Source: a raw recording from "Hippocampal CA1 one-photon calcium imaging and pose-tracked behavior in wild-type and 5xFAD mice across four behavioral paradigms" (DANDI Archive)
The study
The authors image dorsal CA1 through a GRIN lens with a head-mounted miniscope in freely moving mice, in open fields and a contextual fear task. In some tasks, wild-type and 5xFAD (Alzheimer's model) mice receive saline or the NMDA-receptor blocker MK-801.

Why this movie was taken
It is one of 201 sessions collected to ask how CA1 cells represent place, movement, objects and context; it was not chosen for its content. Wild-type female F30, 11 months, saline control, is in a round 98 cm arena on day 2 of 3. The clip starts 512 s into the session, about 12 min after injection. She stays by the wall, at 0-3 cm/s (2 s means); rearing is auto-scored at 0.0-0.3, 1.2-1.7 and 10.6-11.1 s. GCaMP6s brightens as calcium rises. Left: fluorescence, fixed contrast. Right: local dF/F above each pixel's 30th percentile, diffuse background removed, black 0 to white +16%; field-wide changes show only on the left. 178 frames over 59.43 s, about 0.34 s apart, each averaging 10, so fast events are blurred. Pixels 2.47 µm. Motion-corrected by the authors; lossy compression leaves blocky texture; bleaching uncorrected.

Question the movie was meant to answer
Which CA1 cells change their calcium signal during this minute, when and where, and does this relate to the mouse's behaviour?

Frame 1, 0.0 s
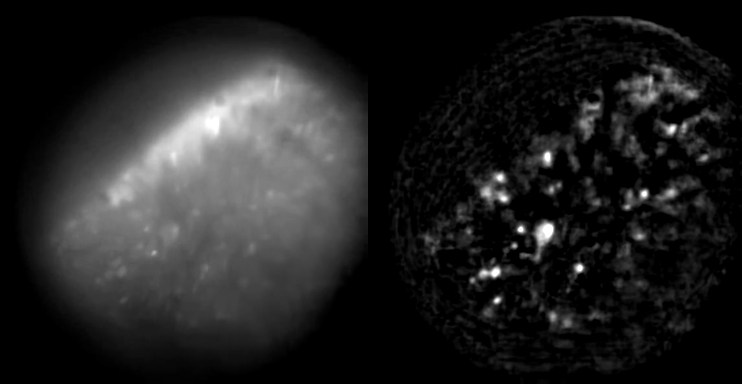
Dorsal CA1 is being filmed from above in an awake mouse. Its pyramidal cells sit in a thin sheet, driven by CA3 and entorhinal inputs and restrained by local interneurons. When a pyramidal cell fires a burst, calcium enters through voltage-gated channels and NMDA receptors and GCaMP6s brightens, fading over a second to several seconds, so the signal follows recent bursts rather than single spikes. The CAG promoter is not specific to pyramidal cells, so some signals may come from interneurons. In other work, sparse subsets of pyramidal cells fire by place, and during rest many join brief synchronous reactivations. This saline-treated wild-type female, slow by the wall, tests what CA1 does with little new spatial input.

As she rears, a scattered set of cells already stands above its own baseline: roughly a dozen compact spots among many quieter neighbours. The strongest is a body that tapers into a branching process, so calcium is raised in its dendrite as well as its soma. At roughly 40 µm across it is about twice as wide as its neighbours and wider than one CA1 soma should be, so overlapping cells or out-of-focus glow may enlarge it. An interneuron in stratum oriens or an obliquely lying pyramidal cell are both possible. The bright raw-fluorescence band along one edge shows dense or out-of-focus label, not necessarily activity, and the hazy patches there are probably blurred neuropil or deeper cells. One frame cannot tie any of this to the rear.

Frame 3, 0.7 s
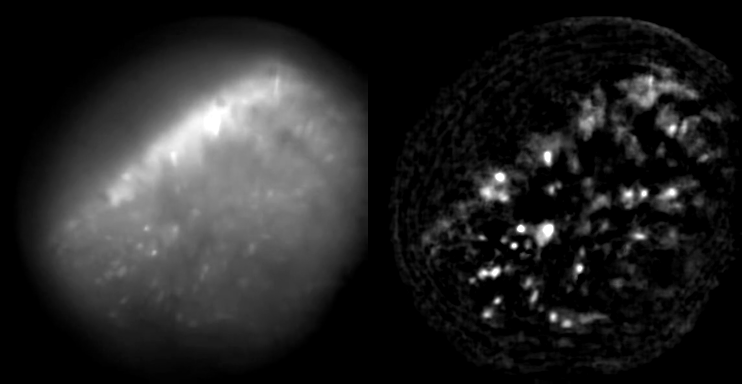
CA1 activity rises across the whole field just as the mouse comes down from her rear. Raw fluorescence climbs about 6% everywhere within 0.7 s, probably because many deeper cells and their neuropil load calcium together, although a change in illumination is not fully excluded. On top of that, some twenty scattered sites gain calcium above their surroundings within about a second, more than independent timing would readily give: two small cells beside the large one, a cell in the cluster near the densely labelled edge, a neighbour of an already active cell across the field, and several cells farther down.

Such a joint rise fits shared excitatory drive. It could be a reactivation burst, but her mean speed over these 2 s is at the top of her range, so a quiet pause is not established and movement or the rear itself could contribute. In other work, CA1 ensembles also synchronise outside ripples, during immobility and locomotion alike (PMC12517686). No ripple recording is available here. The tissue barely moves or sharpens during the rise, so refocusing explains little of it.

The large body behaves differently: its soma stays bright while its process fades. A thin dendrite has much membrane per unit volume, so its pumps probably clear calcium sooner than the soma's.

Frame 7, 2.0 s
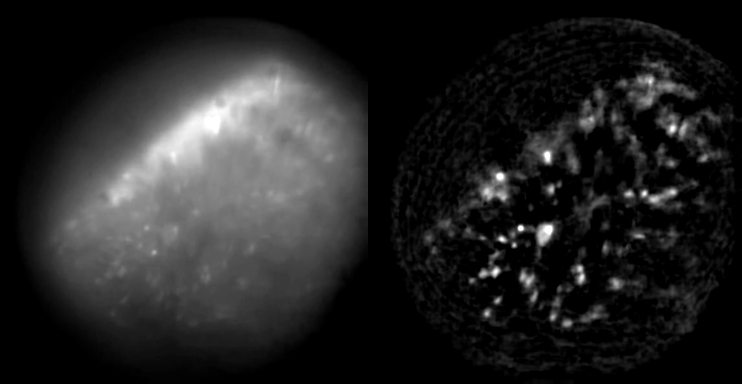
CA1 stays in its raised state while the active set begins to turn over. Field-wide raw fluorescence slips only 1-2% from its peak near 1 s, so the broad calcium load persists through the second rear. Individual cells differ: the two small cells beside the large body dim steadily, as do cells farther down, at a pace that fits GCaMP6s decay after a burst. A patch of cells below the large body has been filling since about 0.7 s. Farther across, one compact cell fades while spots touching it brighten, probably its neighbours.

In a close pair beyond the large body the two members part company. The upper one was already bright at 0 s and is losing calcium, while the lower one switches on at about 1.3-1.7 s, during or just after the second rear. One cell rising at one rear cannot establish rearing-related firing.

The large body looks constant only because it exceeds the top of the dF/F scale; in raw fluorescence it has lost about a fifth of its signal since 1 s. A slowly clearing load is therefore as plausible as sustained firing.

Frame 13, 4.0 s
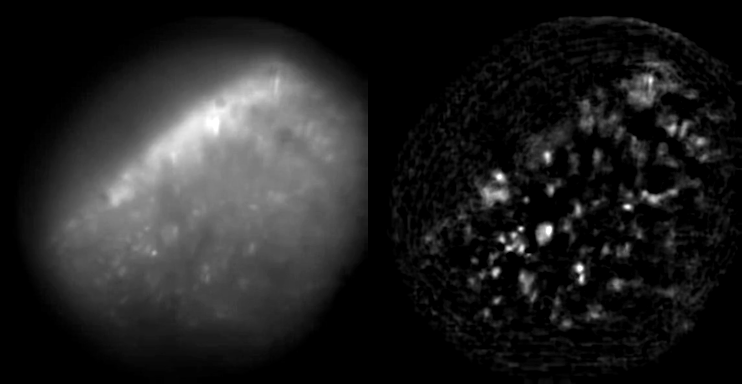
CA1 cells are now firing one after another as the field-wide signal slowly falls, although no rear is scored in this interval. A cell beside the large soma brightens abruptly at 2.7 s and fades over a second or so, the fast-rise, slow-decay shape expected when a short burst loads GCaMP6s. Several small cells on its other side also gain calcium around 2.7 s and stay up. Across the field, a cell next to the elongated active structure starts at 3.0 s and peaks at about 3.4-3.7 s.

Such local changes beside steadier neighbours are hard to explain by focus shift, and their staggered onsets suggest separate bursts rather than one reactivation event. The upper member of the pair, which had been fading since the start, fires again at 4.0 s, without a rear, and its lower partner stays up, so neither cell's activity is confined to rearing.

The large soma gains slightly in raw fluorescence around 2.7 s and then resumes its decline, while its process has largely faded. A small renewed burst on top of a slowly clearing load would explain this.

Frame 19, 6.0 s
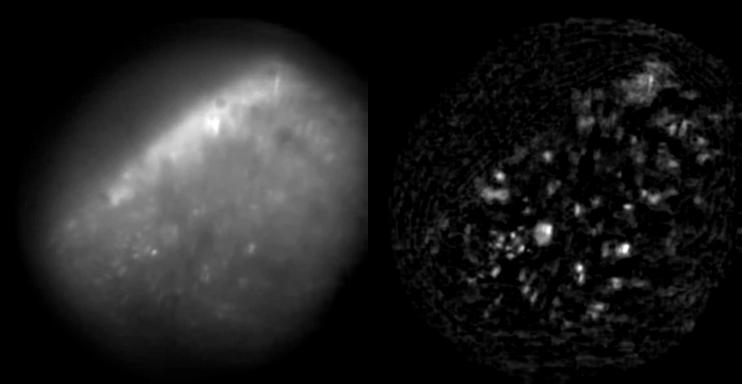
CA1 as a whole is losing calcium while a few cells become active on top of the decline. Raw fluorescence drops by about 4% across the field, and much of the earlier set dims with it, so the broad activation seen at the start is ending rather than being replaced one for one.

Against this, several cells fire at 4.0-5.0 s. Across from the large soma, one cell is faint at 4.0 s, climbs through 4.4-5.0 s and declines only slowly to 6.0 s, also in raw fluorescence. A small cell above it, nearer the large soma, rises over the same second. Slow decline after such a rise suggests some continued bursting, though GCaMP6s's slow decay prolongs any signal. A place field where she lingers could contribute, but position is not shown. No rear is scored.

Meanwhile the cell beside the elongated structure fades over about 2 s, and the pair holds until about 5 s, then dims. In the small-cell cluster, one cell peaks around 4.4-4.7 s and falls, so the cluster is not acting as a unit.

The large soma still looks bright because it exceeds the dF/F scale, but its raw signal falls by about a third between 4 and 6 s. A steadily clearing load, with little new firing, now explains it best.

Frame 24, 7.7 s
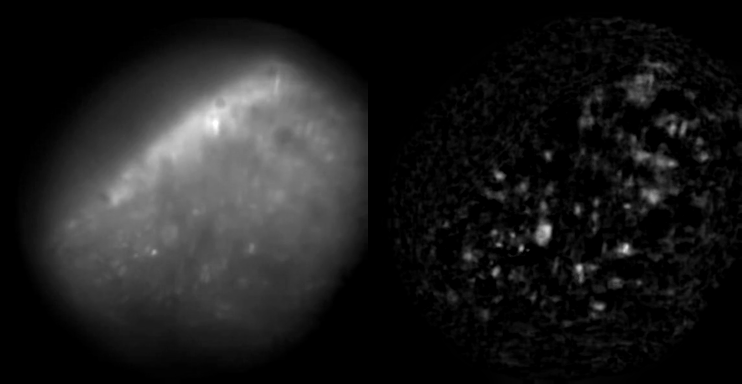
CA1 settles out of its initial raised state, with no rear scored. Field-wide raw fluorescence falls another 5% and levels off by about 7-8 s, and most compact cells fade along with it. Deep cells and neuropil are probably losing calcium together, because this is much too fast for bleaching and the in-focus cells decline over the same seconds.

The small-cell cluster beside the large soma dims mostly between 6.0 and 7.1 s, and a broad patch near the densely labelled edge fades with it. The cell that became active after 4.0 s declines only gradually, consistent with its bursts thinning while GCaMP6s slowly releases calcium. The upper cell of the pair also weakens.

The large soma keeps dimming at a steady rate, to less than half its early raw signal. Tissue detail becomes no blurrier as the small cells dim, so defocus is unlikely to cause the shared decline. By 7.4-7.7 s a small cell bordering the large soma and one across the field begin to brighten within strengthening haze, so new firing starts as the old activity clears.

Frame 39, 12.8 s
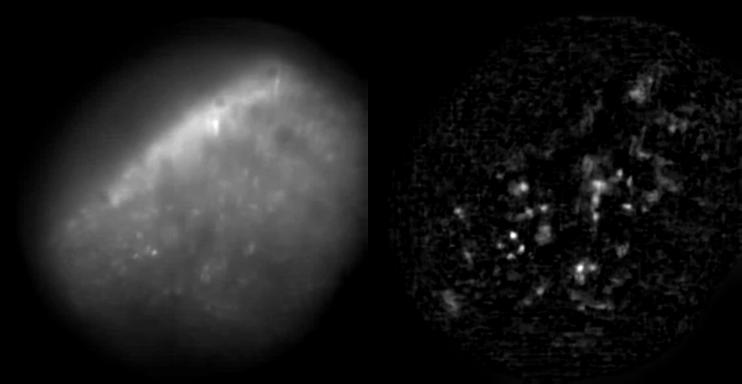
CA1 shifts activity to another set of cells, in staggered order, before and after the third rear. By 8.7 s a compact cell across the field and two cells bordering the large soma have gained calcium. A neighbour of the first follows by 9.4 s, and by 10.1 s one of the two bordering cells fades as the other peaks. Such opposite changes between adjacent cells favour separate bursts over focus shift. Also by 10.1 s, the cell beside the elongated structure that fired at 3.0-3.7 s fires again. These rises precede the rear at 10.6 s.

The upper cell of the pair turns on at 11.1-11.4 s, just as the rear ends. It was its partner that rose at the second rear, and this cell also fired at 4.0 s without one, so simple rear coding is not supported.

At 12.4-12.8 s several cells step up within a second, including different small-cluster members and the lower cell of the pair. A chain now stands out across the field, but its parts did not start together: its lower spots have been bright since about 8-10 s, and only its upper end joins at 12.4-12.8 s. Separate cells or segments are likelier than one neurite lighting at once.

The large soma continues the decline it began before 6 s.

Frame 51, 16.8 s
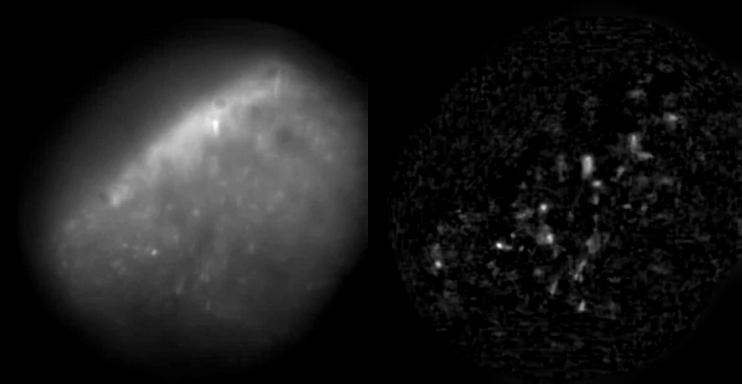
CA1 replaces part of its active set again, although no rear is scored. The chain grows to its longest by 13.4 s, with faint further beads reaching toward the branched cell below, and most of it fades between about 15.5 and 17 s. Its regular beads suggest a varicose dendrite, perhaps an interneuron's, but its lower spots were already fading while its upper ones held a plateau, so more than one cell or segment probably contributes. The cell below loses its bright core while slender branches remain, as calcium clears.

Between 14.8 and 15.4 s a hazy patch near the chain's upper end becomes a compact oblong cell, and two cells toward the densely labelled edge brighten with it. Tissue detail is no sharper then, so shared excitation is likelier than refocusing. At 14.8 s one of the cells bordering the large soma, which had fired at 8.4 s, fires again and then decays.

In the small-cell cluster, the leading member fades by about 14 s while a neighbour gains calcium and dominates by 16.8 s. Those opposite changes favour separate bursts, so the mouse's stillness does not hold one ensemble on.

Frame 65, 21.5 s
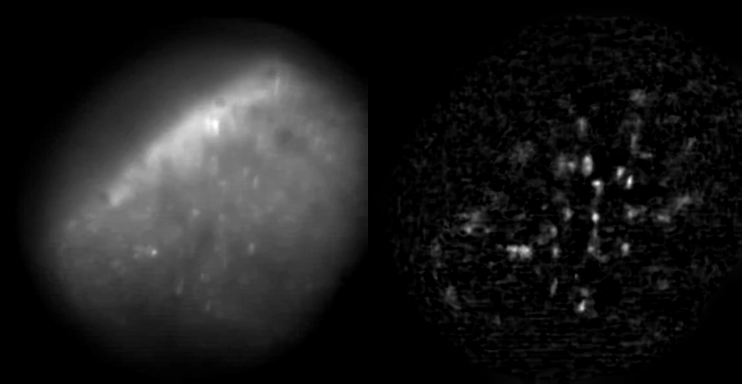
CA1 calls back cells that have fired before, while the mouse stays near the wall with no rear scored. Two neighbouring compact cells and a third farther down switch on together at 20.1 s and are still up at 21.5 s, also in raw fluorescence. None is new: the neighbours were active at about 8-10 s, and the third is the cell that fired at 4.4 s across from the large soma. Tissue detail is unchanged, which favours bursts from shared input over refocusing, though some ten onsets in a second is no more than chance would occasionally give among so many active cells.

In the small-cell cluster, a second spot joins the leader by 17.5 s, both weaken, and from 19.8 s activity widens along the row as the original leader drops out. One cell below the cluster jumps up at 19.1 s, then decays.

The lower beads of the earlier chain light again at 20.1 s, in step with the returning trio. The cell at the chain's upper end had already fired at 17.1 s, so a 3 s gap argues against these beads being its dendrite. The large oblong cell reaches its peak around 19 s and dims only slightly.

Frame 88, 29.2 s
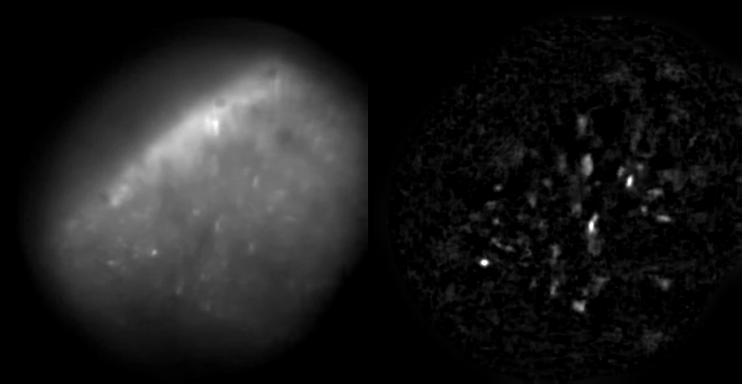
CA1 mixes one strong new burst with returning cells, again with no rear scored. The clearest new burst belongs to a compact cell beyond the small-cell cluster: undetected at 26.5 s, it jumps at 27.2-27.5 s, is among the brightest at 27.9 s and is still high at 29.2 s, also in raw fluorescence. Nearby cells do not jump with it, so it burst on its own.

Returning cells include the upper member of the pair, which fires weakly at about 22.2 s, and the compact cell across the field, which had fired at 8 and 20 s and fires again at 24.8 s and once more near 29 s.

A tapering cell body brightens abruptly at 24.8-25.2 s where the beads have just faded, and stays up with a hazier extension below. The line may therefore include this cell's processes.

A broad patch beside the steady oblong cell peaks near 22.8 s and decays over several seconds. As the cluster dims, a curved row of spots fills in between about 23.8 and 25.2 s. Their onsets are spread over more than a second, so separate neighbouring cells are likelier than one beaded neurite, and unchanged tissue sharpness argues against refocusing.

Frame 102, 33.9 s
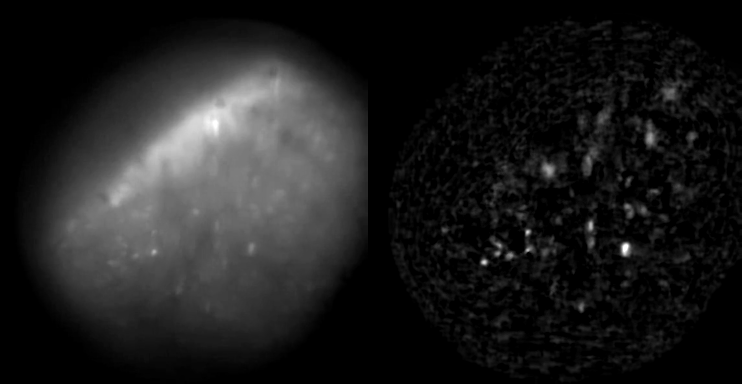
CA1 ends one set of slow calcium decays and then begins a broader rise, again with no rear scored. The compact cell that dominated at 29.2 s and the tapering cell body take about 6-7 s to lose half their signal, against a typical 2-3 s for other cells here, so their firing probably thinned out rather than stopping at once.

Between 29.2 and 30.6 s an oblique row of spots builds up one after another and fades by about 32-33 s. Onsets spread over more than a second do not fit one neurite depolarising as a whole; neighbouring cells firing in turn, or calcium rising in separate segments, fit better.

After about 32.2 s raw fluorescence begins to climb across the whole field, by several percent within 1.5 s, most strongly over the dense label, so haze appearing by 33.9 s probably reflects calcium in neuropil and deeper cells. Two small spots near the cluster strengthen at 32-33 s, the upper already active since 30.6 s, and neighbours join by 33.9 s. At 33.6 s the cell across from the large soma's place, which fired at 4.4 and 20.1 s, fires a third time and also brightens in raw fluorescence, while a patch near the dense edge lights in the same moment.

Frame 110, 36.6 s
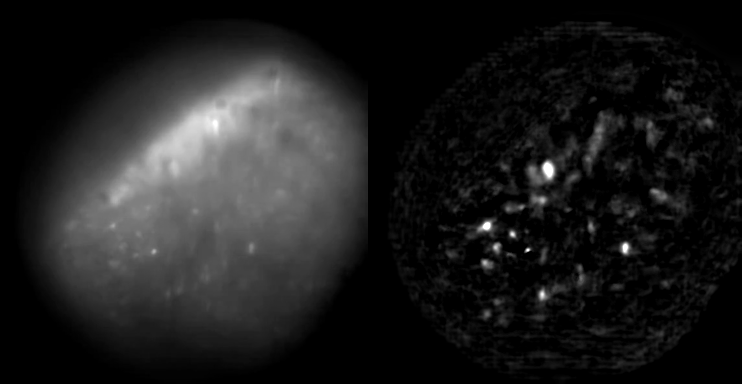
CA1 adds strong bursts on top of a field-wide rise, still with no rear scored. Raw fluorescence across the field peaks at about 34.3 s, some 10% above its level two seconds earlier, then settles partway, so many cells and their neuropil were probably excited together before the individual bursts stand out.

Near the densely labelled edge, a cell that was only a hazy patch at 33.9 s saturates the dF/F scale by about 34.6 s, while its raw signal keeps climbing until about 36 s. A climb this long suggests repeated bursts. I earlier read the haze as probably deeper cells or neuropil; at least this patch was a cell starting to fire.

The cell that fired for a third time at 33.6 s declines only slightly, so focus shift cannot easily explain its neighbours' changes. The upper member of the pair fires again at 34.3 s. Beside the small-cell cluster another cell is strong by 35.6 s, joined by a smaller one, and a cell farther down follows at 36.3-36.6 s. These staggered onsets mean a shared drive, if present, was followed by each cell's own timing.

Meanwhile haze beyond the edge cell resolves into a smooth band by 34.9 s, perhaps a dendrite, though a vessel border is possible.

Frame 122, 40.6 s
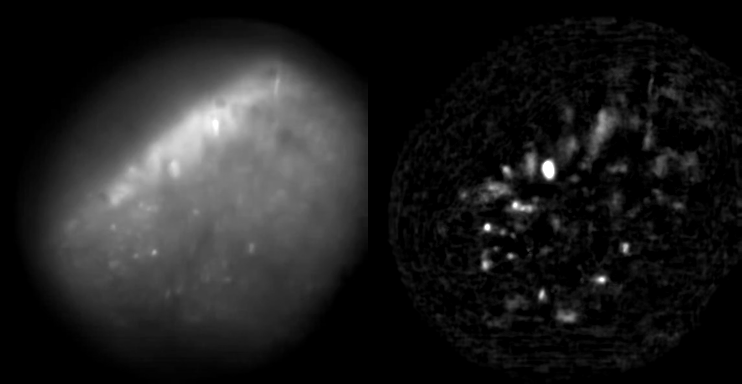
CA1 combines one long activation with briefer, staggered ones, again with no rear scored. The cell near the densely labelled edge exceeds the dF/F scale throughout, but its raw signal shows what is happening underneath: it steps up at about 37.3 s, holds, and reaches its highest level at 40.3-40.6 s. New rises on an already high signal point to repeated firing rather than one slowly clearing burst.

Farther down, a cell that is little more than haze at 37.3 s lights sharply by 37.6-37.9 s, then loses about half its raw signal within 4 s, as expected for a burst followed by calcium clearance. The isolated cell above it is already declining and barely changes at that onset, which argues against refocusing. In the small-cell cluster, two tiny spots dim while a lower neighbour strengthens by 39.3 s, another local handover.

From 39.6 s small cells between the cluster and the edge cell brighten, one of them climbing through 40.6 s, and at 40.3-40.6 s broad patches strengthen as raw fluorescence starts to rise across the field. Shared input is likely, since tissue detail keeps its sharpness. A thin line already present in raw fluorescence also stands out, which a very small displacement could cause.

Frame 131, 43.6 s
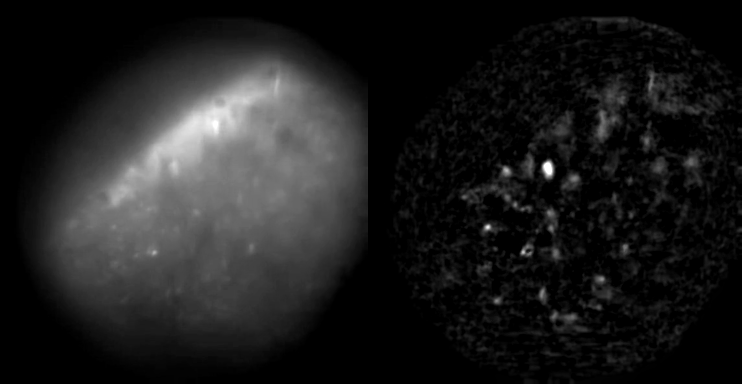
CA1's compact cells mostly lose calcium in this interval. The edge cell still exceeds the dF/F scale, but in raw fluorescence it peaks at 41 s and has lost about a fifth by 43.6 s, so its firing is already slackening. The small cells between the cluster and edge cell are mostly gone by 42.3 s, and the isolated cell and its lower neighbour keep fading, as expected when bursting stops. No rear is scored. The field-wide signal, in contrast, stays raised until about 42 s, so the quieting is not yet general.

New rises interrupt it. Below the edge cell, bordering the place once held by the large soma, an elongated patch appears abruptly at 41.3-41.6 s, separates into small spots by 42.3 s and weakens by 43.6 s. It could be a brief discharge in a few neighbouring cells or a stretch of dendrite. At 42.6 s two cells far down near the edge of the field fire in the same third of a second, one of them active at the start of the clip.

A small cell already bright in raw fluorescence gains a crescent by 42.3 s and a dark-centred ring by 43.6 s. Its core stays constant while its flank brightens, so an adjoining cell or process may have lit, or it moved by less than a micrometre.

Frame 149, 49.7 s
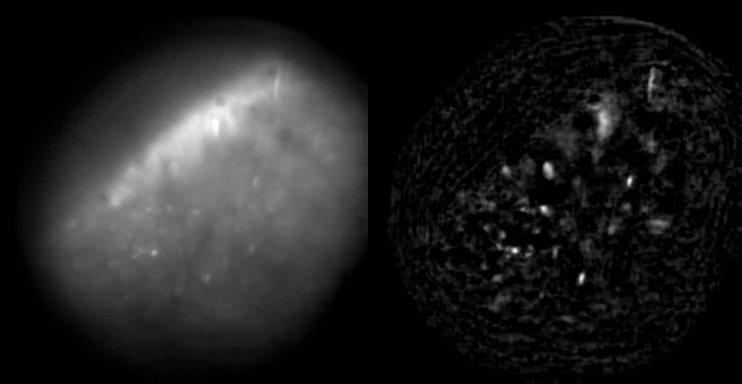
CA1 winds down its longest activation while cells across the field burst one after another, several of them for a second time or more, again with no rear scored. The edge cell's raw signal falls steadily from about 80% of its peak to 40% by 49.7 s; only the clipped dF/F scale makes it look full until about 46.7 s. Its repeated firing has probably slackened, leaving GCaMP6s to report the clearance.

Two well-separated cells farther across switch on strongly, the first at 44.0 s and the second at 44.4-44.7 s, and stand out in raw fluorescence. The second is the lower member of the pair seen early on. The first fades over the next few seconds, while the second declines only gradually. At 46.3-46.7 s the compact cell above them, active at 8, 20 and 25 s, lights again, and so do the two cells that had bordered the large soma at 8-10 s, one dominating by 47 s. Those three had been active together before. The small-cell cluster strengthens by 48.0-48.7 s.

From 48 s raw fluorescence climbs about 6% across the field to a peak near 49.7 s, while her mean speed is at the top of its range. Fine detail softens then, so a small focus or motion blur probably contributes to the broad patch, the thin line and the dimming of compact cells.

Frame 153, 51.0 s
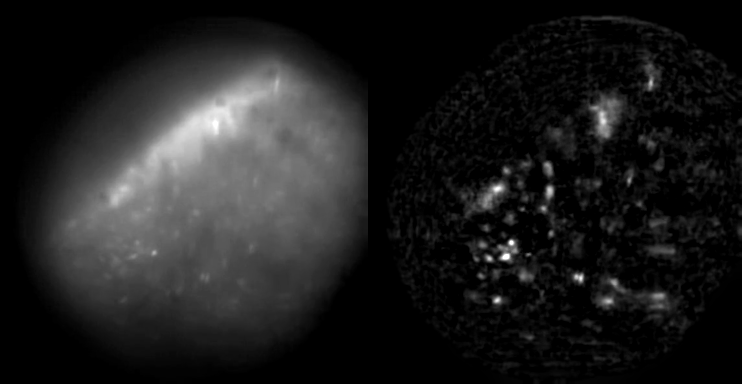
CA1 recruits a group of cells within about a second, as the field-wide rise peaks at 49.7-50.0 s and begins to fall, again with no rear scored. In the small-cell cluster, a cell beside the previous leader switches on at 50.0 s and dominates by 50.4 s; another just above follows by 51.0 s. A cell well below the cluster, which had fired at 42.6 s and at the start, also appears at 50.0 s and is strong by 50.4 s, while the edge cell changes little. A broad rise with cells bursting near its peak fits shared excitatory drive, but about ten onsets in a second can arise by chance here, so a reactivation event is not established.

Between the cluster and the dense label, a hazy patch climbs steadily and gains a bright core by 51.0 s, probably a cell loading calcium along with nearby neuropil. Two compact cells across the field lose calcium.

From 50.7 to 51.0 s a cell below the edge cell brightens strongly, which is too large and too local to be refocusing. A compact cell also becomes a doublet and a branching streak sharpens farther away. Fine tissue detail is recovering from its softening at 49.7 s, so refocusing may contribute to these last two.

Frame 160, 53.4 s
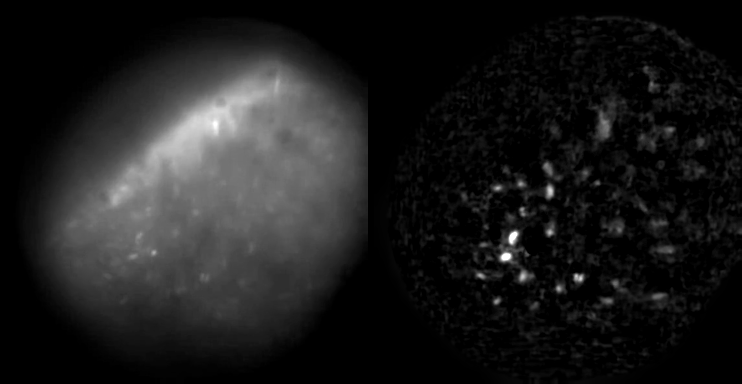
CA1 concentrates activity in two neighbouring members of the small-cell cluster while the field-wide signal drains away, again with no rear scored. The cell just above the leader extends upward at 51.7 s and by 52.0 s is a larger, slightly displaced bright body. An adjacent cell has probably switched on as the first faded, although one cell intensifying is possible. The previous leader dims through 52.7 s, then brightens strongly by 53.1-53.4 s to above its first peak, which fits a renewed burst adding calcium before the earlier load had cleared. Both stand out in raw fluorescence, and their different timing argues against one shared optical change.

Most smaller cluster spots and the hazy patch toward the dense label fade by 52.4 s, leaving only a compact core in the patch, and the branching streak weakens too. Raw fluorescence falls by about 3% across the field meanwhile and tissue detail is no blurrier, so calcium clearance is likelier than defocus. The edge cell keeps losing calcium. At 52.7 s a small spot appears where the large soma had been at the start; it is far smaller, so it could be one part of that cell or another cell overlying it. The doublet stays split throughout, so it may be two adjacent cells rather than the passing optical effect I suspected.

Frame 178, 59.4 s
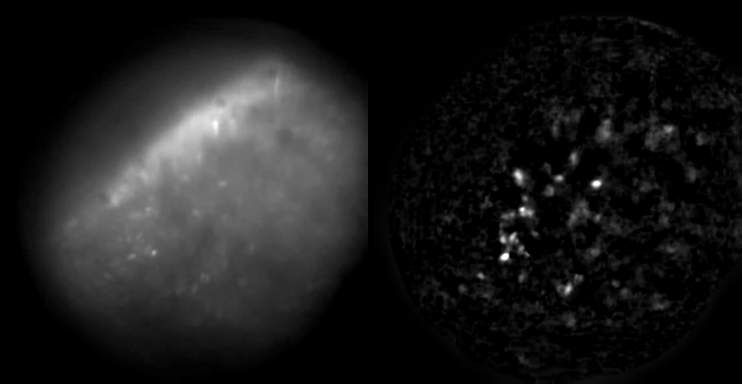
CA1 keeps passing activity between cells to the end of the clip, with no rear scored. In the small-cell cluster, the lower member's raw signal falls by about a third after 53.4 s, then jumps at 56.8 s to its highest level of the minute before easing, so it has fired in at least three bursts. Its upper neighbour loses calcium from about 56 s as a smaller cell beside it switches on at 57 s, so the two are not locked together.

An isolated cell across the field lights at 55.1-55.4 s, weakens, then brightens more strongly by 59.1-59.4 s, also in raw fluorescence; two separate bursts are likely. It is the cell that fired at the upper end of the chain at 12.8 and 17 s. Toward the dense label, another cell jumps up by 57.4 s and declines slowly. By 58.4 s a cell appears beside the doublet, which fades but stays split, supporting two adjacent cells. Some local haze strengthens from 55.4 s although the field as a whole dims slightly, so neuropil or deeper cells may contribute there.

Over the minute, activity kept changing for 48 s without a scored rear, so rearing cannot explain most of it. Much of that change was the same cells returning rather than ever newer ones. Place or internally generated activity could drive this, but neither is tested here.

